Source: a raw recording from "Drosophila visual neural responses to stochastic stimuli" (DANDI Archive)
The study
The authors alter ion channel expression in single cell types of the fly's motion-detection circuit, to ask how the timing of excitatory and inhibitory inputs sets the speed tuning of motion detection. Mi1 is a medulla neuron that excites T4, the direction-selective cell for moving light edges.

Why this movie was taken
It is one of many recordings of Mi1 activity in control flies and in flies with an added channel, collected to compare their visual responses. This living female expresses the bacterial sodium channel NaChBac in Mi1. Mi1 neurons in the optic lobe carry GCaMP6f (brighter when calcium rises), imaged by two-photon microscopy at 930 nm. One greyscale fluorescence panel; scale not recorded. The session used visual stimuli, but what was shown during this clip, and when, is not stored. The clip is an excerpt (raw frames 949-1728 of 10105), 0 to 59.69 s, 195 frames, each averaging 4 raw frames (about 0.31 s, assuming the stated 13 Hz; the series header says 3 Hz). Averaging blurs fast events. Frames appear already motion-corrected, so black margins and jumps can occur; stripes or uniform flicker are probably stray stimulus light. Contrast is fixed; bleaching is uncorrected. The clip was not chosen for its content.

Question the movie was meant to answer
Does fluorescence in these Mi1 neurons change during the clip, and if so where, when and how fast?

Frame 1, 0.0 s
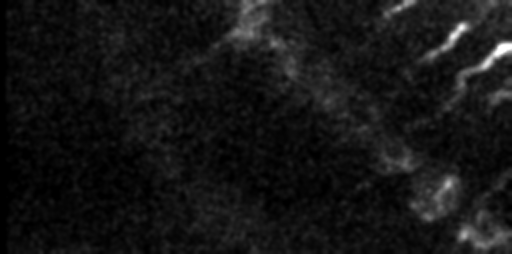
Mi1 neurons carry the light-increment signal through the fly's motion circuit. There is one per medulla column, with a cell body in the outer rind and a neurite that descends through the layers and arborises mainly in M1, M5 and M9/10. In other work, L1 releases inhibitory glutamate in the dark. Brightening reduces that release, so Mi1 depolarises, calcium enters, and its cholinergic terminals excite T4 dendrites in M10. Here Mi1 also carries NaChBac, a voltage-gated sodium channel that opens on depolarisation and inactivates slowly. It could amplify or prolong responses, or even sustain depolarised plateaus, and so alter the timing of excitation to T4. GCaMP6f reports the resulting calcium, more slowly than voltage.

At this moment GCaMP6f signal is strongest in a few thin, roughly parallel processes, probably Mi1 neurites running along neighbouring columns, and it fades along their length. A fainter diffuse band probably contains finer arbors, while the rounded profiles with dim centres could be cell bodies with indicator-poor nuclei or clustered arbors. The bright processes may hold more calcium, but they may also contain more indicator or lie better in the focal plane. One frame cannot separate these, so only changes over time will show whether they are active.

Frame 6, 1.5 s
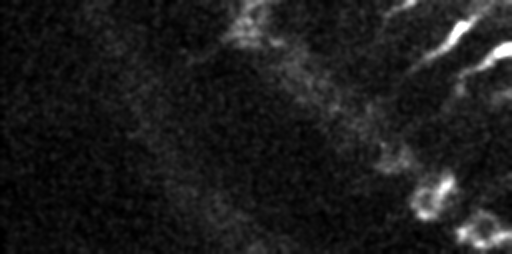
The Mi1 population probably raises its calcium by 1.5 s, most strongly in one inner ringed columnar unit. Its ring dims slightly at 0.6 s, climbs from 0.9 s and about doubles its starting signal by 1.5 s, as does the short bar alongside. The ringed neighbour at the field edge gains about 70%, the small arbor on the other side about 40% and the far cluster about 30%. The dark tissue also brightens a little, but so unequal a gain is not uniform stray light. These profiles sit in a row along the diffuse band, so I now favour columnar arbors in one medulla layer over cell bodies, with the bar perhaps a neurite joining its arbor.

A rise over several hundred milliseconds would fit calcium entry during depolarisation, which NaChBac might prolong, but with no stimulus record the trigger is unknown. Focus is a rival explanation: the bright neurites also change in visible length, one extending while its neighbour loses its thin end, as slight tissue movement would produce. Whether the profiles stay bright or decay with their shape unchanged will help decide.

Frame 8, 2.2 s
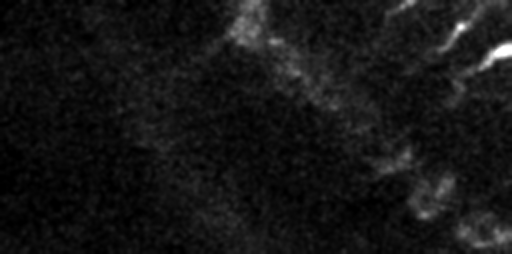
The calcium rise in the two ringed Mi1 columnar units looks brief: both rings and the inner bar dim step by step at 1.8 s and again by 2.2 s, each losing roughly half its signal while keeping nearly the same outline. That favours calcium being cleared as the cells repolarise, and a fall over about 0.6 s is within the range of GCaMP6f decay. NaChBac is therefore not holding this peak for long, although the indicator's lag and the averaging hide any plateau of a few hundred milliseconds.

The inner and edge units decline together rather than in sequence. The small arbor on the other side loses about a quarter of its signal, while the far cluster, after a dip at 1.8 s, is close to its earlier level, so the columns are not simply following a uniform light change.

Focus remains a rival. One neurite shrinks to a thin segment with a bright bead while the next stays bright, and such a change of shape suggests slight tissue movement as much as falling calcium. A repeat of the rise with unchanged neurites would be stronger evidence of activity.

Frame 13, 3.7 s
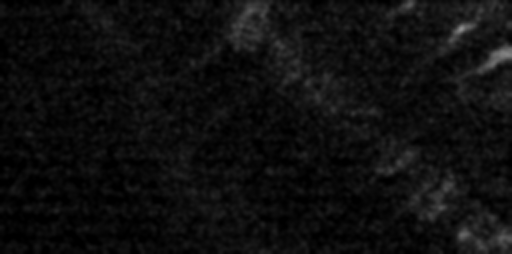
The Mi1 population drops to a lower calcium level between 2.5 and 3.7 s, probably because its columns repolarise together. Both neurites, both rings, the small arbor and the far cluster lose roughly half their 2.2 s signal, and the main processes stay recognisable at the same places, so movement alone does not explain the fall. The faint background light also stops swinging at about this time, which hints that a visual stimulus may have ended, although none is recorded.

The columns do not fall in step. The two rings first brighten at 2.5 s; the inner one fades by 2.8 s, while the edge one stays bright through 2.8 s and declines afterward, as separate calcium transients in neighbouring columns would. The edge neurite halves at 2.5 s as the rings brighten, and both neurites partly recover with crisp outlines at 3.4 s before dimming again, so shifting focus still adds to the neurite changes. With a single fall, a shared loss of drive cannot yet be told from a slow change of focus.

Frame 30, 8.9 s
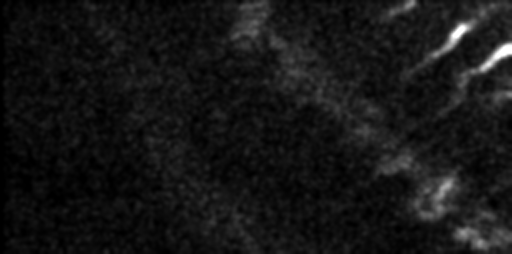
The inner ringed Mi1 column fires the clearest local calcium transient so far, alone, during a low phase of the whole population. Between 4.0 and 4.3 s its ring and bar more than triple, with a sharp unchanged outline. The edge ring, small arbor and far cluster gain much less, and the neurites brighten by about 60–75%. The ring has lost most of the gain by 4.6 s and is back near its low level by 4.9 s. A smaller repeat comes at 5.5 s and is gone by 6.2 s. Stray light or whole-field movement would not single out one column, so local depolarisation is the best reading. NaChBac could favour such spontaneous events, but that is a guess.

The rest of the population stays low until 8.3 s, apart from neurite gains at 5.5 and 6.8–7.1 s. Then, by 8.9 s, both neurites more than double, and both rings, the bar, the small arbor, the far cluster and the band brighten too. The background light starts to swing again at the same time, so a shared visual drive is plausible. The edge neurite shows its kinked continuation toward the arbor band, and a faint second band deeper in may be another arbor layer.

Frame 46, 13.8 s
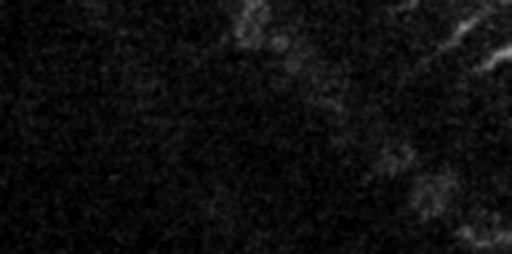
The Mi1 population holds a raised calcium level for nearly five seconds, from 8.6 to 13.2 s, then loses about half its signal within 0.6 s. Through the raised phase the neurites, rings, bar and far cluster fluctuate but on average stay well above their 2.8–8.3 s level. By 13.8 s they all fall together, much as they did after 2.5 s. The background light, unsteady during the bright phase, settles again at about the same time. The repeat makes shared repolarisation after a loss of visual drive the likeliest cause. Movement adds something, because the edge neurite loses its kinked continuation and two small round profiles show beside the far cluster.

Within the bright phase the columns differ. The edge ring brightens at 9.8 s while its inner neighbour dims, and the inner bar peaks at 12.0 s. Whether NaChBac helps to hold the raised level cannot be judged here.

At 12.3–12.9 s a thin process runs from the far cluster toward the deeper band, which supports that band being a second Mi1 arbor layer, though which layers these are is uncertain.

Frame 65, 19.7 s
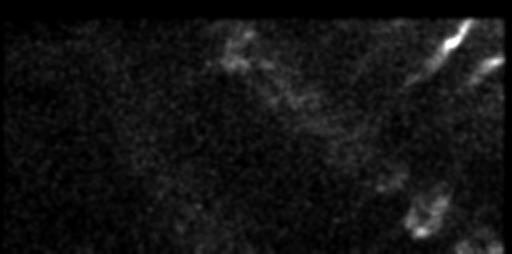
The Mi1 population stays in a low-calcium phase for about five seconds, while the brain slides through the focal plane and changes which stretches of each cell are seen. By 15.7–16.6 s both neurites sharpen, and the one nearer the field edge again shows its kinked course toward the arbor band. A bright spot, probably another Mi1 process crossing the plane, appears beside it at 16.6 s. By 17.8 s that spot and the kinked stretch have faded. From 18.5 s the alignment drifts, and at 19.4 s nearly every compartment dims and loses its outline. At 19.7 s a large shift coincides with a much brighter, thicker inner neurite, while the edge neurite is cut short. The living brain probably moved, perhaps through muscle or haemolymph pumping.

Calcium may still contribute. The inner bar brightens briefly at 16.6 s without its ring. The ring is slightly raised from 18.2 to 19.1 s, dips, then nearly triples at 19.7 s, when the arbor band and deeper band also strengthen and the background light has become unsteady again. Shared depolarisation could raise all of these, but the jump in position makes this weak evidence, and it shows nothing specific about NaChBac.

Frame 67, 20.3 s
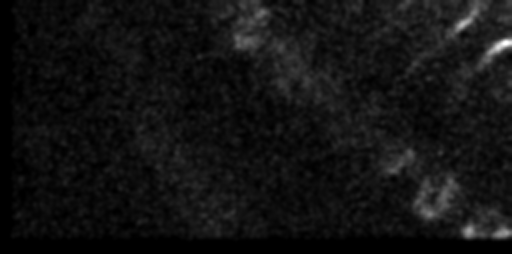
The Mi1 tissue is probably still moving through the focal plane, and this explains most of the signal change better than calcium does. At 20.0 s nearly every compartment dims and loses its outline together, while the alignment jumps. Averaging raw frames across that jump would blur the arbors, so this is not evidence of a shared repolarisation. By 20.3 s the two neurites have swapped: the inner one, thick and bright at 19.7 s, is a thinner strand with a faint tail, while its edge neighbour has become a crisp, bright curve. Opposite changes within 0.6 s, with altered shape, fit different stretches of each process entering the plane.

The inner ringed arbor recovers its outline but stays dimmer than at 19.7 s, while its bar is sharper. The edge unit shows two bright spots at the margin of the imaged tissue. Local calcium changes could contribute to either, but the brightening I noted at 19.7 s now looks less like shared depolarisation, and NaChBac's effect cannot be judged here.

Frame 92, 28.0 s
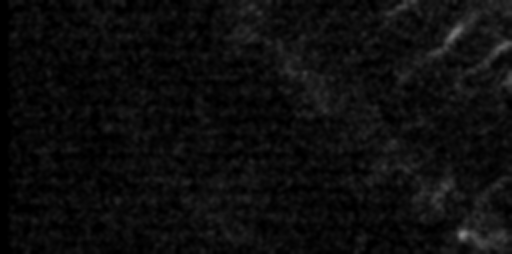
The Mi1 population shows one shared peak at 22.5 s and then settles into a low-calcium phase. At 22.2–22.5 s both neurites, both rings, the inner bar, the small arbor and the deeper band brighten together, the inner ring as strongly as at 12 s. They fall back by 22.8 s. The background light is swinging here, as in earlier bright phases, so visual drive may have been present from about 19 s. The tissue was still sliding back into place, however, and the neurites' kinked stretches were out of focus, so the strength of the response cannot be judged. From 23.1 s the background is steady and most compartments stay weak.

The columns still act separately within the low phase. The far cluster brightens at 24.9 s and again at 26.2 s, and is already declining when the edge ring peaks at 26.8 s. The inner ring barely changes through these events. Uniform stray light would not do this, so small local calcium rises are plausible.

By 28.0 s the rings and far cluster fade, yet both neurites show longer, thinner courses toward the arbor band, so the plane has probably shifted slightly. No plateau attributable to NaChBac is evident.

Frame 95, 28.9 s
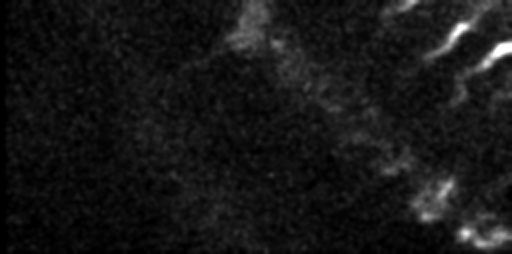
The Mi1 population undergoes a shared calcium rise here, because several columns and both parts of the cells brighten together over 0.9 s, as they did at 8.3–8.9 s. The ringed arbors, the inner bar and the far cluster climb step by step in nearly the same places and reach two to three times their 28.0 s signal, while the dark tissue gains much less in absolute terms, which argues against uniform stray light. Depolarisation opening voltage-gated calcium channels would do this, and NaChBac could add to it. The background light begins to swing again, so a visual trigger is plausible, though none is recorded.

The inner neurite gains most of its signal by 28.3 s, before the arbors, dips and returns at 28.9 s, whereas the edge neurite rises steadily. Voltage spreads along so short a cell in milliseconds, so this lag is not conduction; different calcium kinetics or focus are likelier. Focus clearly contributes: the edge neurite's hooked end and the far cluster's thin process toward the deeper band emerge as the inner neurite loses its faint tail. The dim start at 28.0 s may also exaggerate the rise.

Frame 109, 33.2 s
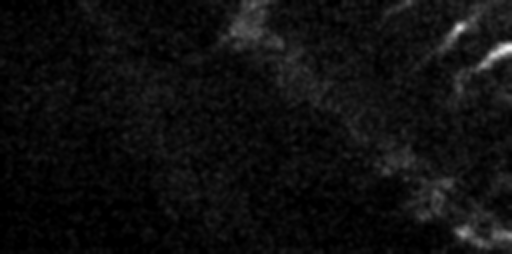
The Mi1 population holds a raised calcium level from 28.6 to 32.9 s, on which brief swings ride, and then falls at 33.2 s. Rings, far cluster and inner neurite dip at 29.5 and 31.1 s and recover between, but most compartments stay above their earlier low-phase level even in the dips. This resembles the raised phase from 8.6 to 13.2 s in length and ending. The outlines are among the most stable of the clip, so repeated depolarisation explains the swings better than movement, although at 29.5 s the inner neurite is cut short while its neighbour keeps its hook. Falls within about 0.6 s suit GCaMP6f. In other neurons NaChBac plateaus typically last over 100 ms (PMC12487611), which this averaging could hide.

Columns still differ at 32.6 s, when the edge ring jumps to its strongest signal of this phase as the inner neurite thins.

At 31.7 s the edge neurite's thin continuation heads toward the small arbor just inward of the inner ring, so it probably supplies that arbor rather than the edge ring. A faint process above the inner bar at 32.6 s supports that bar being a neurite.

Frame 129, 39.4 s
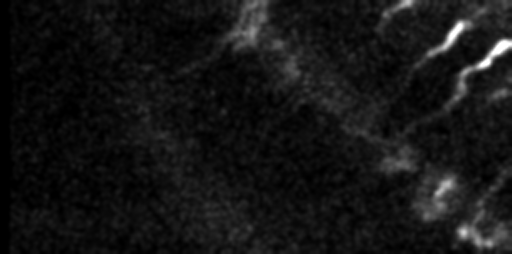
The Mi1 population passes through another low-calcium phase of about five seconds and then brightens strongly, repeating the cycle seen around 23–29 s. Neurites, arbors and far cluster stay weak from 33.5 to 37.8 s, apart from a brief gain in the inner neurite at 36.0–36.3 s. The neurites lead the return: by 38.5 s they strengthen, including a third one farther inward, while the far cluster and inner ring are still faint. The inner ring and bar follow at 38.8 s, and by 39.4 s the far cluster and deeper band have joined them.

Calcium entry across columns explains this rise best, because compartments in both arbor layers roughly double within 0.9 s while most of the tissue between stays dark, and because a similar step came about ten seconds earlier. More of each process also comes into view and the alignment drifts slightly, so movement probably adds to the neurites' early lead. A NaChBac-sustained depolarisation cannot be inferred.

The anatomy is firmer: the edge neurite now runs nearly continuously to the small arbor inward of the inner ring, as suggested at 31.7 s, and a separate thin process reaches the edge ring. This fits Mi1's one-neurite-per-column arrangement.

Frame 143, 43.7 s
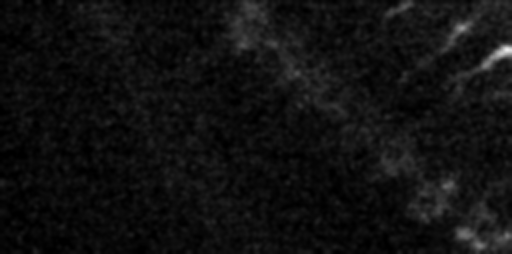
The Mi1 population again holds raised calcium for about five seconds, from 38.8 to 43.4 s, with dips that differ between compartments. By 40.0 s the inner neurite and inner ring are back near their low-phase level and the far cluster has lost a third, while the edge neurite stays bright. These arbors recover by 40.9 s, peak at 41.5–41.8 s, and both rings and the far cluster then remain fairly bright through 43.1 s. At 42.2–42.5 s both neurites blur and dim while the arbors stay bright, so that dip is probably local movement or focus rather than a cell-wide fall in calcium.

This raised phase matches those at 8.6–13.2 and 28.6–32.9 s in length. Continued or repeated visual drive, smoothed by GCaMP6f, could produce it. Slow NaChBac current might help, but nothing here separates the two.

By 43.7 s rings, far cluster and neurites all dim, with their positions largely kept, and the background light becomes steady. Shared repolarisation is the likeliest reading, and the 0.6 s fall suits indicator decay, though the edge neurite also loses most of its kinked stretch, so movement contributes.

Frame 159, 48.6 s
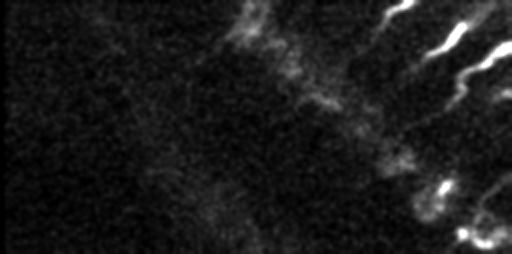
The Mi1 population has a shared calcium rise by 48.6 s, after some four seconds of low signal. From 43.7 to 47.7 s the neurites and inner ring stay mostly weak. The edge ring strengthens from 45.2 s, and at 46.8 s it peaks together with a partial gain in the neurites and far cluster but not in the inner ring, so columns still differ. The return begins at 48.0 s, but most of it comes in one step at 48.6 s, when the edge neurite's kinked course and the third neurite more than double and both rings, the inner bar, the far cluster and the deeper band brighten too.

Because much of this anatomy was already in view and the tissue between gains little, calcium entry explains the step well. Focus still contributes, since a segment strengthens beside the edge neurite.

Shared rises have begun near 8.6, 28.3, 38.5 and 48.0 s, after low phases of about five seconds. The rise expected near 18.5 s fell in the large tissue shift. A ten-second cycle, with unsteady background light in each bright phase, points to a repeating visual drive more than to body movement. NaChBac could enlarge such rises, but this cannot show it.

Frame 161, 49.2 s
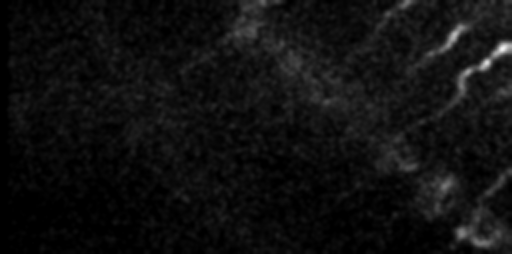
The Mi1 population probably repolarises and clears calcium here, ending the shared rise within 0.6 s. Neurites, both rings, the inner bar, the far cluster and the deeper band all dim by 49.2 s. The edge neurite's kinked course stays traceable to the small arbor even as it fades, and is more continuous at 49.2 s than at 48.9 s. A process that stays in view while losing signal favours a calcium fall over simple loss of focus, more clearly than most earlier dips.

The decline is staggered: the inner bar has already dropped sharply at 48.9 s, while the edge ring and neurites fall most afterward. Columns or compartments may clear calcium at different rates, but the inner ring also changes form and the segment beside the edge neurite fades out, so movement still contributes.

This speed is within GCaMP6f's decay range. NaChBac is therefore not visibly holding a multi-second plateau after this rise, although it could still prolong depolarisation briefly.

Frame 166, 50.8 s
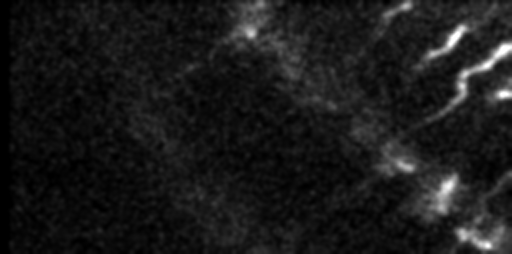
The Mi1 population has two brief, shared calcium rises, peaking at 49.8 s and more strongly at 50.8 s. Neurites, small arbor, inner bar and far cluster gain together in both, each within about 0.3 s, and the deeper band strengthens too, more clearly at 50.8 s. The edge neurite's course to the small arbor stays traceable throughout, so its gain is not simply a process entering focus.

Movement still matters. The thin process to the edge ring is faint at 49.8 s and clearer at 50.2 s, opposite to the others, and the small arbor takes on a forked outline at 50.5 s. The background is brighter at both peaks and darker between them. Added light of that size is far too small to explain the gains in the bright processes, but it would fit Mi1 depolarising whenever the stimulus brightens.

With 48.6 s, these peaks come about 1 s apart, so the fall at 49.2 s was a trough in a faster series riding on the ten-second cycle. The neurites stay above their low-phase level in the troughs, while the inner ring and bar return close to theirs. NaChBac is thus not holding the arbors depolarised across a whole second.

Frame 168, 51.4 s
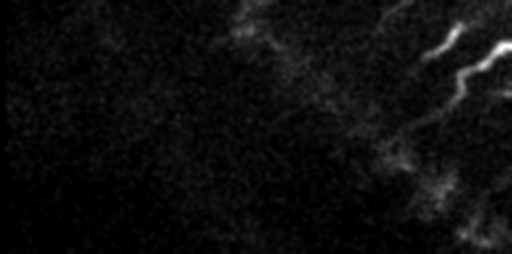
The Mi1 population probably repolarises after the 50.8 s peak, and its arbors lose calcium signal faster than its main neurites. The inner bar and deeper band are already weaker at 51.1 s, and by 51.4 s both rings, the small arbor and the far cluster have dimmed strongly. Meanwhile the inner and edge neurites stay bright near their outer ends. The edge neurite's course to the small arbor stays traceable, so loss of focus does not easily explain its fading lower stretch. Thin arbor branches, with more membrane per volume, could clear calcium faster than thick neurites.

Movement still contributes. The thin process to the edge ring becomes more continuous at 51.1 s and then nearly vanishes, and the far cluster's process toward the deeper band is lost as well. The surrounding tissue also darkens, so less stray light may exaggerate the fall. Another decline within 0.6 s gives no sign of a long NaChBac plateau.

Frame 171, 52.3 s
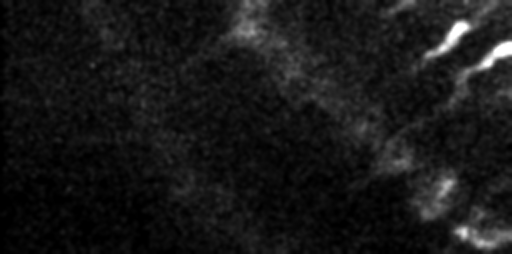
The Mi1 population begins another calcium rise, but its cells and compartments join at different times. By 51.7 s the inner bar nearly doubles, the far cluster and the third neurite farther inward regain signal, and the deeper band is faintly back. The edge ring strengthens steadily to 52.3 s. The small arbor and the inner neurite stay weak until they brighten sharply at 52.3 s. Because one neurite rises early and one arbor rises late, this is a difference between columns at least as much as arbors leading neurites. Separate visual input to each column could stagger them.

Movement accounts for much of the neurite change. At 52.3 s the edge neurite's outer end is thicker and brighter, but its kinked stretch is dimmer than at 51.4 s, and the thin process toward the edge ring gains only modestly before levelling off. Different stretches are probably crossing the focal plane, and the brighter background leaves room for a little stray light.

The strongest neurite signal returns about 1.5 s after the last peak, so the roughly 1 s pace I noted at 50.8 s is not regular. NaChBac's contribution remains unresolved.

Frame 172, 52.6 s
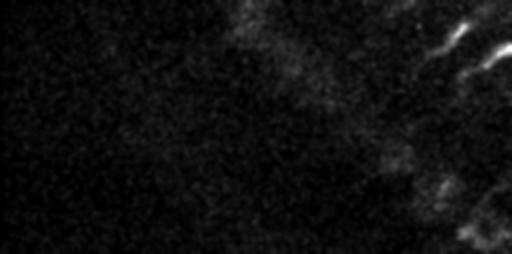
The Mi1 population probably loses calcium again as its cells repolarise, this time with neurites and arbors falling together within about 0.3 s. The inner and edge neurites keep their positions but become dimmer and thinner, partly because their brightest stretches no longer saturate. The far cluster, small arbor, inner bar and edge ring all weaken, and the deeper band nearly vanishes. So large a drop in one step is fast, though possible for GCaMP6f decay, and it shows no NaChBac plateau outlasting the 52.3 s peak.

Movement probably adds to the speed. The edge neurite's course to the small arbor, which stayed traceable through earlier falls, is now broken beyond its kink, while the thin process reaching the edge ring becomes clearer and that ring's outline changes. The tissue between also darkens, so less stray light may contribute.

The thick neurites fall here as abruptly as the arbors, which weakens my suggestion at 51.4 s that thin branches clear calcium faster.

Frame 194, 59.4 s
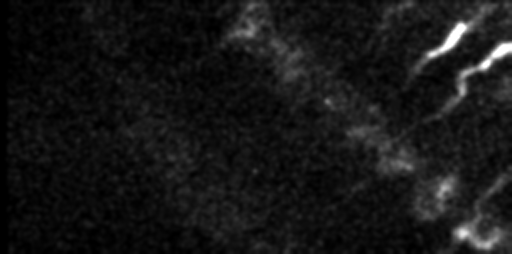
The Mi1 population first rebounds, then spends about five seconds at low calcium, then rises strongly together between 58.2 and 59.4 s. At 52.9–53.2 s the inner neurite, both rings, the inner bar and the far cluster recover most of the signal lost at 52.6 s, so the bright phase that began near 48 s lasts until about 53.5 s. From 53.8 s neurites and arbors stay mostly weak and the background light is steady. The inner neurite recovers briefly at 54.8 s and the edge neurite at 56.0 s as its neighbour fades, so focus or column-specific activity still varies.

The rise starts at 58.5 s in the edge neurite. The far cluster peaks at 59.1 s and is already falling when both neurites and the edge ring are brightest at 59.4 s. The edge neurite's kink was already traceable at 57.2–58.2 s and keeps its place as it brightens, which favours calcium entry. Movement contributes too: its course now reaches the small arbor, while a third neurite farther inward loses sharpness.

This rise again follows the previous one by about ten seconds and coincides with renewed background swings, so periodic visual drive is likelier than body movement. NaChBac's contribution is unresolved.

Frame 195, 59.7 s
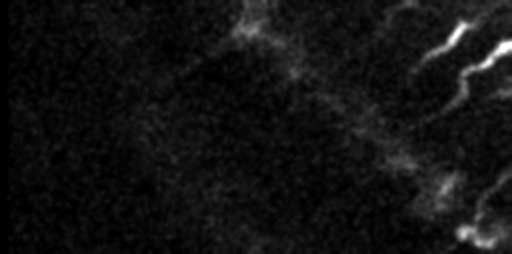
The Mi1 columns probably begin to lose calcium after the 59.4 s peak, but unevenly, and some of the change is movement. The inner neurite thins and dims, and the edge neurite fades along its kinked stretch while its outer end stays bright. Both keep their courses, which suits falling calcium. The small arbor, inner ring and bar, and edge ring weaken too. The far cluster, however, holds its signal or gains slightly, and its thin process toward the deeper band reappears. The segment beside the edge neurite also sharpens as that neurite's last link to the small arbor disappears, so the focal plane has probably shifted.

Over the clip, fluorescence changes on two time scales: raised and low phases of about five seconds each, repeating every ten, and faster swings of 0.3–1 s on top. Single peaks fade within about a second, but the raised phases around them last 4–5 s. The clip ends about a second into the last one, so this fall may be one of its swings rather than its end, and without controls NaChBac's effect stays unresolved.

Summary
Mi1 neurons run one per medulla column, and in other work they depolarise to light increments and excite T4. Here GCaMP6f reports their calcium, while NaChBac could alter their depolarisation. Parallel neurites lead toward a band of columnar arbors, with a fainter, probably second, arbor layer deeper in. The edge neurite follows a kinked course to a small arbor.

The whole visible population alternates between raised and low signal about every 10 s. Raised phases last 4–5 s (until 2.5 s, then 8.6–13.2, 28.6–32.9, 38.8–43.4, 48–53.5 and from 58.5 s) and average about 1.7 times the low phases. The cycle expected near 18.5–23 s shows only peaks at 19.7 and 22.5 s, because the brain slid out of place. Faster shared swings ride on the raised phases, strongest at 48.6, 49.8 and 50.8 s. Columns also act alone: at 4.3 s the inner ring and bar more than triple during a low phase. There is no obvious net trend.

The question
Yes, fluorescence changes in neurites, ringed arbors, the far cluster and, weakly, the deeper band. Shared rises take about 0.6–1.2 s and the falls about 0.3–1.2 s; single swings take 0.3–0.6 s, at the sampling limit. Calcium is the likeliest main cause: outlines largely persist, the small alignment shifts do not follow the signal, and bright processes gain far more than the background. Movement dominates only around 19.4–22 s and adds to several neurite changes. The faint background flickers in raised phases and is steady in low ones, so a visual stimulus, probably about 5 s on and 5 s off, likely drives the cycle, although its record is missing and the times rest on the assumed frame rate. A control fly and three other NaChBac recordings alternate with about the same period, so the rhythm is not a NaChBac effect. NaChBac plateaus in other neurons typically last over 100 ms (PMC12487611), which this averaging could hide.

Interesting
1. Fast shared peaks tend to coincide with brighter background during raised phases. Mi1 may be following stimulus luminance. Moderate to low confidence, since stray light adds some signal. Test: correlate the unaveraged recording with the stimulus log, and repeat with a calcium-insensitive red marker.

2. In the one control fly viewed, the raised phases are smooth, whereas this fly and three other NaChBac recordings fluctuate about three to six times more around their trend. NaChBac could make Mi1 responses more phasic or erratic; different movement, brightness, focus or stimulus could do the same. Low confidence. Test: matched stimuli and signal levels in many flies of each genotype, with voltage imaging.

3. Single columns can fire alone: the inner ring at 4.3 s, and the far cluster then the edge ring at 26.2–26.8 s. Spontaneous NaChBac-driven depolarisation or local input could cause this. Moderate confidence that the 4.3 s event is local, low for its cause. Test: volumetric imaging in darkness, with and without NaChBac.

